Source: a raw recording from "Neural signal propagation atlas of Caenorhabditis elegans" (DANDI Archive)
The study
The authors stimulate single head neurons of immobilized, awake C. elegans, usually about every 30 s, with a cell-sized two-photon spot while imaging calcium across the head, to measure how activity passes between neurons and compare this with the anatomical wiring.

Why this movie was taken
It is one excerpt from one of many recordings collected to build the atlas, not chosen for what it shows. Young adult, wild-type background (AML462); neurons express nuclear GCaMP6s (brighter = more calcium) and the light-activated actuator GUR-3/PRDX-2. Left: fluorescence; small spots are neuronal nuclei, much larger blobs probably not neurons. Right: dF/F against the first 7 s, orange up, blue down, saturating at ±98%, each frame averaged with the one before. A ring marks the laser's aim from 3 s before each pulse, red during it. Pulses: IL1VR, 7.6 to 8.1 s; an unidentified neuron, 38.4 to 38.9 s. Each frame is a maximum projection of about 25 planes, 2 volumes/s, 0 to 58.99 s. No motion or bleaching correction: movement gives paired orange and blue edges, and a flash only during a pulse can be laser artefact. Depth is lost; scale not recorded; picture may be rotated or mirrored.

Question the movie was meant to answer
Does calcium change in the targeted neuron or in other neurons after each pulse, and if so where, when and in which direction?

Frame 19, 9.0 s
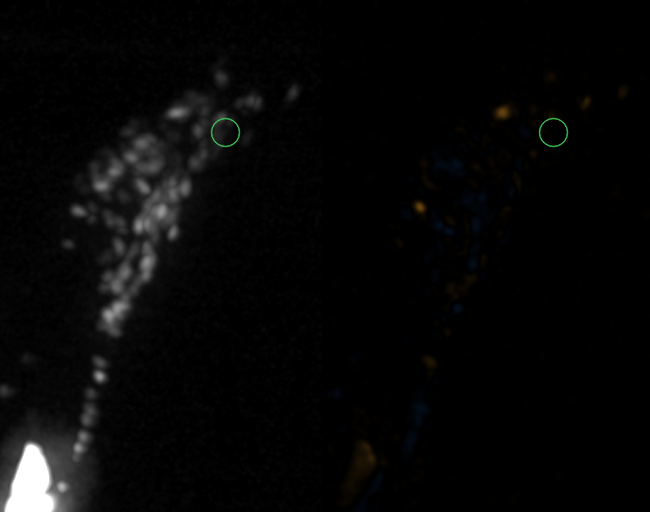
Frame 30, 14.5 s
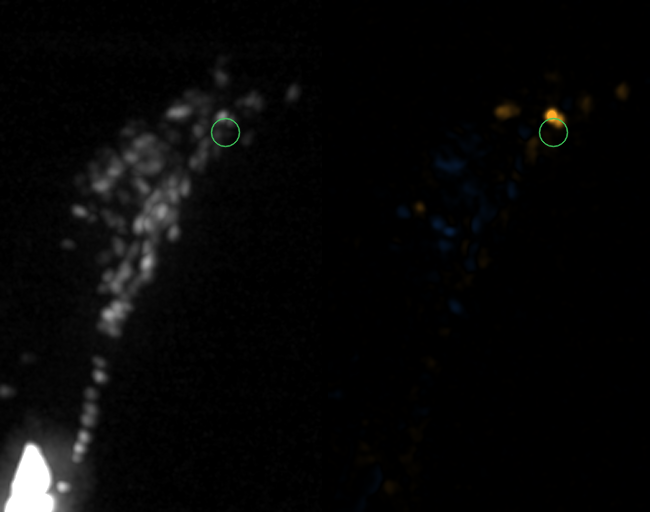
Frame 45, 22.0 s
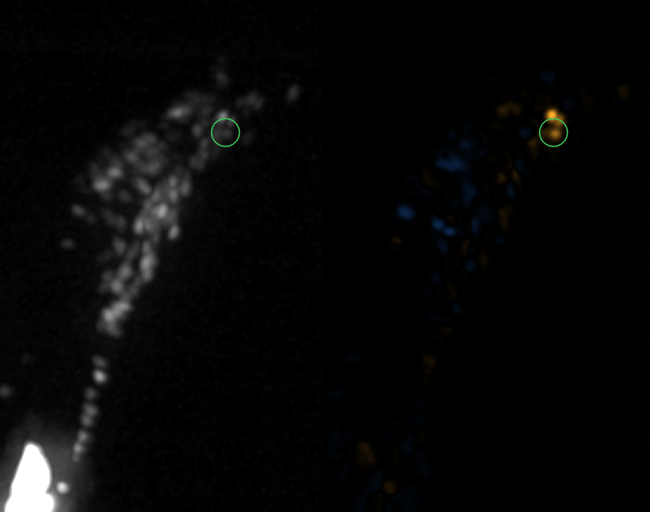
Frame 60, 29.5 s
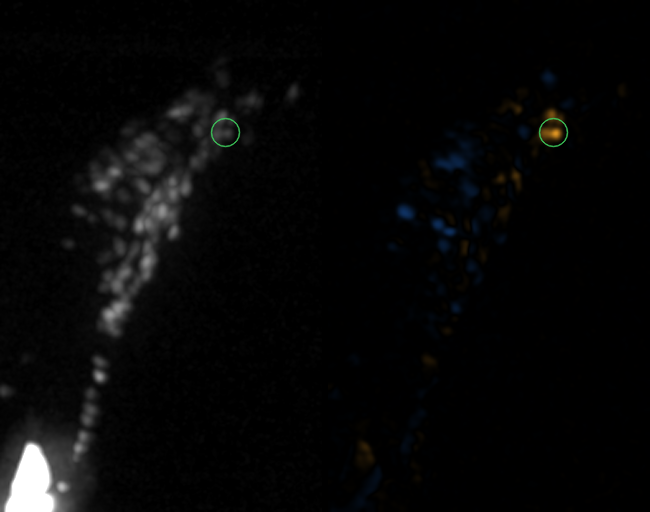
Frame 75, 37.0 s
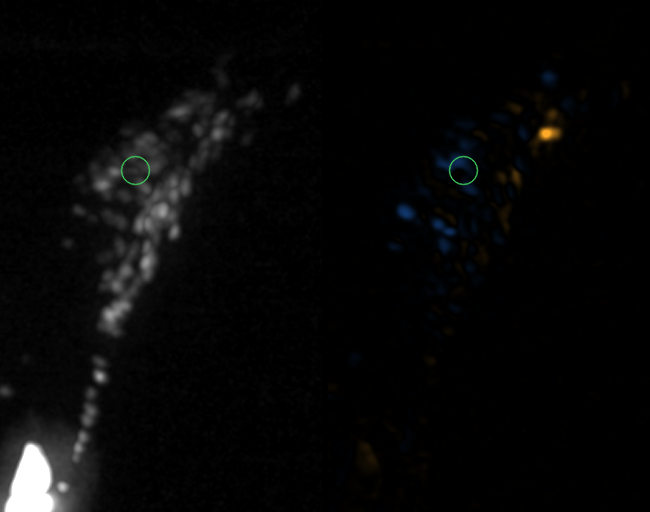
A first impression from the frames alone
Calcium activity passes in turn through adjacent nuclei for about 25 s after the IL1VR pulse. Seen: a nucleus beside the aim point rises from about 10 s, with a touching partner from about 12 s. The aim-point nucleus rises from 16 to 24 s, and its ganglion-side neighbour overtakes it by about 34.5 s while the earlier cells fade. The spots change strength in place. Known: a 0.5 s direct drive would not by itself stagger neighbours by many seconds. Inference: this could be slow peptide or mutual excitation among inner labial and neighbouring cells, long-lasting actuator signalling with different delays in stray-lit cells, or spontaneous sequential activity. My summary notes a similar staggered sequence in another animal (rec_16073244), which makes coincidence somewhat less likely.

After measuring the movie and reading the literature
Neurons near a laser target brighten at different times
After one half-second laser pulse aimed at a worm head neuron, four nuclei at or next to the aim point brightened at half-rise times spread over more than 20 seconds and the last kept rising, but one pulse in one animal, with a weaker partial repeat in a second, cannot show that the pulse caused it or that one neuron passed activity to the next.

What could not be tested comes first. The movie holds one IL1VR pulse in one animal, 7.6 s of prior baseline, and no depth. Repeated pulses, identities of the responders, unstimulated recordings and unc-31 mutants are needed to assign a cause, and none was available.

What is seen is sound. Four spots at or beside the aim brighten without moving. A and its partner B are half-risen 3.4 and 4.9 s after the pulse, C at the projected aim centre after 12.4 s, and D after about 27 s. Two fixed spots describe C and D far better than one moving spot (95% against 54-61% of variance). Drift stays at about 0.7 px or less, and three neighbouring nuclei stay flat while a fourth fades. Because the picture is a maximum projection, nuclei that look adjacent may lie at different depths, and the brightest can hide a dimmer one; the separation in the plane is still real. Frame averaging affects the colour panel only, and I measured the other one. The excerpt is too short to give a spontaneous rate.

"Passes in turn" is not shown. D leaves baseline before C and never falls, so the order holds for half-rise times only, and no link between cells was measured.

Whether the pulse caused it is open. With one rule applied to all 11 marked pulses, 5 have two or more risers within 12 native pixels of the aim, 3 have one and 3 have none. For this pulse 7.3% of sham nuclei do as well, which is weak, and my earlier, stronger figure included a cell added by hand. Cell E rose 2.6 s before the pulse, ventral-cord spots rose late and far away, and pulse-free clusters appear in 2 of 6 windows, although those follow earlier pulses. Main pulse 2 has two near risers as well, with the farther one first.

Is it special to IL1VR? A gap above 5 s between near risers occurs in 2 of 2 IL1VR pulses and 1 of 9 others (ASER). That mildly favours an IL1VR effect, but the two animals differ in spatial order, and in the second the aim nucleus hardly changes. Flash strength there does not predict delay, so simple stray light does not explain it alone.

I commit, at about 40%, to pulse-triggered recruitment of several nearby cells with different delays; spontaneous activity (30%) and IL1VR-specific slow signalling (25%) remain serious rivals. The nearest paper, the source, says most close neighbours do not respond and responses vary in timing. What is left as new is a description of one event with one partial repeat.

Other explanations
1. Spontaneous or network activity coinciding with the pulse, ~30%. For: E rose before the pulse; distant X, Y and G rose at 8-10 s; ventral-cord rises at 47-57 s; pulse-free clusters in 2 of 6 windows. Against: 5 of 11 pulses have near-aim clusters; paper reports very little spontaneous activity at this imaging light; main itself has no such cluster in its 20-37 s window.
2. IL1VR-specific slow synaptic or peptide signalling, ~25%. For: >5 s stagger in 2 of 2 IL1VR pulses, against 1 of 9 others. Against: order differs; ASER also shows it; n=2 animals, no identities of responders, no unc-31 test.
3. Peroxide diffusion, heating or damage, ~4%. Against: no order with distance (A at 10-11 native px first, C at ~1 px later). Not tested.
4. Motion, focus or one moving nucleus, ~1%. Against: checks.

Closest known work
Nearest: PMC10632145 (opened): same data; responses vary in timing, most close neighbours do not respond. Left as new: only a description of four staggered nuclei at one IL1VR pulse, with a partial repeat in one other animal.
PMC11228852 (opened at passages): same actuator; stimulating AIYL gives large responses in AIYL, AIMR and AIML. No staggered local cluster in the passages read.
PMC9521893 (opened at passages): GUR-3 and PRDX-2 in peroxide sensing; makes rival 3 conceivable, not a test.
PMC13014349 (abstract only): off-target two-photon activation of proximal cells, another system.
PMC7615469 (opened; no match for IL1/IL2): neither supports nor opposes.

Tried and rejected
Withdrawn from my first report: 'four of six risers near the aim, 1.7% of shams'. I had added D by hand; the automatic list had 5 risers, 3 near. The uniform rule gives 2 merged risers near, 7.3% of shams. Also withdrawn: ASHL as a clear staggered case (gap 1 s), 'aim first' for ASHL, and drift '<=0.5 px' for the whole image (0.7 px in part).
I had omitted main pulse 2, which has two near-aim risers. Earlier sham counts used false nuclei in the saturated blob. First C/D fits used mis-set positions, replaced in a check.
Rejected as sole cause: motion, laser flash, flash dose setting delay.

